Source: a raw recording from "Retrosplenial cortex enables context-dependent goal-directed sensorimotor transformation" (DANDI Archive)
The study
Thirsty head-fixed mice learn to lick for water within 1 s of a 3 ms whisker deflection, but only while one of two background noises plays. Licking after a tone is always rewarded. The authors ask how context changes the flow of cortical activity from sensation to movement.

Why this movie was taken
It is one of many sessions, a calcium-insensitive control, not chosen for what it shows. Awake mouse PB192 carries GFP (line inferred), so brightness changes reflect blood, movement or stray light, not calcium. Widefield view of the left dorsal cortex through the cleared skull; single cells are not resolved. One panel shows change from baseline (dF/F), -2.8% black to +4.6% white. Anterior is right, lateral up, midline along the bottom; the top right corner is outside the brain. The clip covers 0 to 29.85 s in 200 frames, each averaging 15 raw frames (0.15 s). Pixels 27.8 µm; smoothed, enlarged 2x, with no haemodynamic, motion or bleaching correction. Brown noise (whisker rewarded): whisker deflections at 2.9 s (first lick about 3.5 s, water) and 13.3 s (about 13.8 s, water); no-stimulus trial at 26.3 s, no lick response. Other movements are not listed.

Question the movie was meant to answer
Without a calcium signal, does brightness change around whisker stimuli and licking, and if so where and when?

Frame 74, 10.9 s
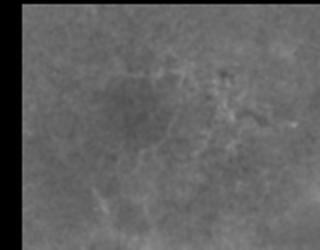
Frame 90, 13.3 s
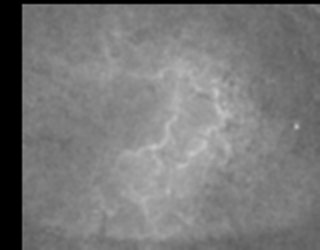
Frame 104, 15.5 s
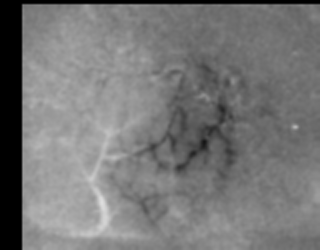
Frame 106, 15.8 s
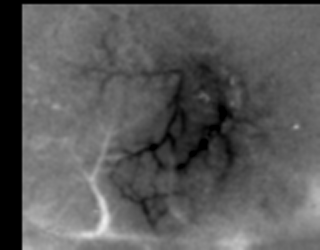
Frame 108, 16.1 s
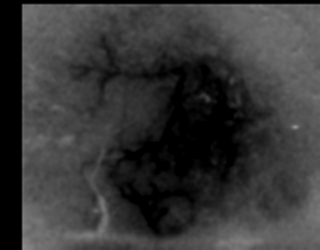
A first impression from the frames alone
One bounded territory often opposes its surroundings: blood-richer at rest, spared during filling. The patch slightly darker than its neighbours at 10.9, 11.8, 12.8 and faintly 26.4 s occupies nearly the same place as the area that stays lighter at 16.1-16.2, 17.0 and 22.9 s. The notes describe these as separate events. Its edge follows the arteries sharply, so it looks like a vascular or functional unit. Inference: its vessels may have damped reactivity, blood may be redistributed to neighbours, or it may dilate on its own schedule. Damping alone would explain 11.8 s, where only the surroundings brighten, but less easily 10.9 s, where the patch itself dims. If it is barrel cortex, whisker trials are filling the tissue around it more than the expected target.

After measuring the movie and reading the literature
Barrel-sized cortical patch dims once
In one stretch of one movie, a patch under a millimetre wide at about the whisker area dimmed more than the cortex on every side of it for about two seconds, perhaps by taking in blood, while its apparent escape from larger blood fillings is mainly because the cortex in front of it and nearer the midline fills more.

First, what the claim lacks: there is one sustained dim-patch event in this movie and no robust repeat in four others, and no whisker trace, barrel map or haemoglobin wavelength was available here.

The mouse carries GFP, so a darker pixel most likely means more light-absorbing blood. The first reader proposed one bounded territory, blood-rich at rest and spared when its surroundings fill.

The resting half holds once. From about 10.3 to 12.9 s a smooth patch, 0.48 mm2, darkens between the lateral artery, an anterior branch and the posterior vein. It is darker than all four sides by 0.18 to 0.58% dF/F. Models of outside tissue fitted without this event leave 0.32 to 0.51% unexplained, more than at nearly all of 180 other positions. The approximate whisker S1 coordinate lies inside it. Embossed motion edges come and go while it stays. Yet over all times 8 to 13% of positions show an equal four-sided dip, and the drop beyond that of its neighbours since the preceding seconds is only 0.12 to 0.24%. Each pixel's zero is its own 25th percentile, so this is a change, not a resting state.

The filling half depends on the neighbour chosen. In three of three fillings the patch is about 1% lighter than anterior and medial cortex, equal to or slightly darker than lateral cortex, and darker than posterior cortex. It sits on a gradient. Separate spots make it lighter on every side briefly near 17 s, but a sustained test over full quadrants finds no such episode.

'Opposes' is not supported. Patch and ring move together (r 0.97, gain 0.86, no lag), and the correlation stays positive, 0.72, after removing the global signal, though that is low for the field. Contrast maps of rest and filling anticorrelate widely, not only here. The reader's refutation test is not fully met, because a scaled copy misses the one dimming.

The other session of this mouse repeats the gradient; its faint dimming at 11.2-14 s fails the sustained test. The other animals show no exceptional patch event.

Best explanation: graded cortex-wide filling, plus one small local blood increase at or near whisker cortex. Blood, whisking and barrel identity are inferred. A chance local vascular fluctuation remains a serious rival.

The source passages I read do not report it; its analysis focuses on the first 120 ms. Local haemoglobin rises in whisker cortex with a neighbouring fall and uneven blood occlusion of GFP are known. The case is chiefly a caution: a calcium-insensitive control can show a barrel-sized patch.

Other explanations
1. Gain scaling or a chance local fluctuation: gain explains the fillings and most of 26.4 s; it leaves -0.26 (ring model) to -0.51 (held-out models) at 10.35-12.8 s. But comparable four-sided dips occur somewhere in time at 8-13% of positions, so an unremarkable local vasomotion fluctuation is about 25% likely.
2. Damped reactivity of a bounded unit: patch fills like lateral tissue and more than posterior tissue (peak-to-trough, event 2: patch 4.28, posterior 4.02, lateral 3.74, anterior 5.11 clipped, medial 5.45). About 10%.
3. Blood steal between patch and surround: no negative partial correlation, lag 0. About 5%.
4. Per-pixel baseline: makes the wording 'blood-richer at rest' meaningless, and moves apparent timing in the other session; the main event survives median re-zeroing.
5. Motion, focus or uneven light: embossing at frames 67 and 72 comes and goes while the smooth patch stays. About 5%.
6. GFP dimming by pH, or an oxygenation change: inseparable at one wavelength. About 10%.
Projection and averaging: 15-frame averaging, 0.8 px smoothing and a linear grey scale cannot make a 0.75 mm patch lasting 2 s, though they hide fast onset. Viewing through a single focal plane mixes depth and surface vessels, so tissue and pial blood cannot be separated. The 30 s excerpt sets the 25th-percentile zero and limits the count to one event.

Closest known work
Nearest, opened in passages: PMC9010417, awake mice, optical spectroscopy. Same: total haemoglobin rises in the whisker region, with a fall in an adjacent anterior region in low-locomotion whisker trials. Differs: applied 2 s stimulation, repeated trials, several wavelengths. Left as new: only one barrel-sized dimming with no logged stimulus in the preceding 7 s, seen in a GFP control.
Opened in passages: PMC12119086: GFP brightness changes by haemodynamic occlusion, heterogeneous over dorsal cortex. Differs: V1 and ACC, locomotion and visual stimuli.
Abstracts only: PMC11931294 (locomotion responses by vessel type in whisker cortex) and PMC8270975 (hyperaemia along arbours, anaesthetised); PMC11023696 (vasomotion by autofluorescence shadow).

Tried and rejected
Negative partial correlation: +0.72. Lag: 0. Outline overlap at 6.6-7.2 s and 22.5 s: leaked segments, unusable. Map anticorrelation as proof of a special unit: general over the field. Motion-triggered dimming: lag correlation weak and mixed, -0.31 and -0.29 at 1.8 s but other lags of either sign. Sustained lighter-than-all-sides episode: 0 runs in 5 movies. Repeat at 11.2-14 s in the same mouse: fails the sustained test. Component residuals centre on the excluded ellipse by design, so they were compared only with identically treated positions.

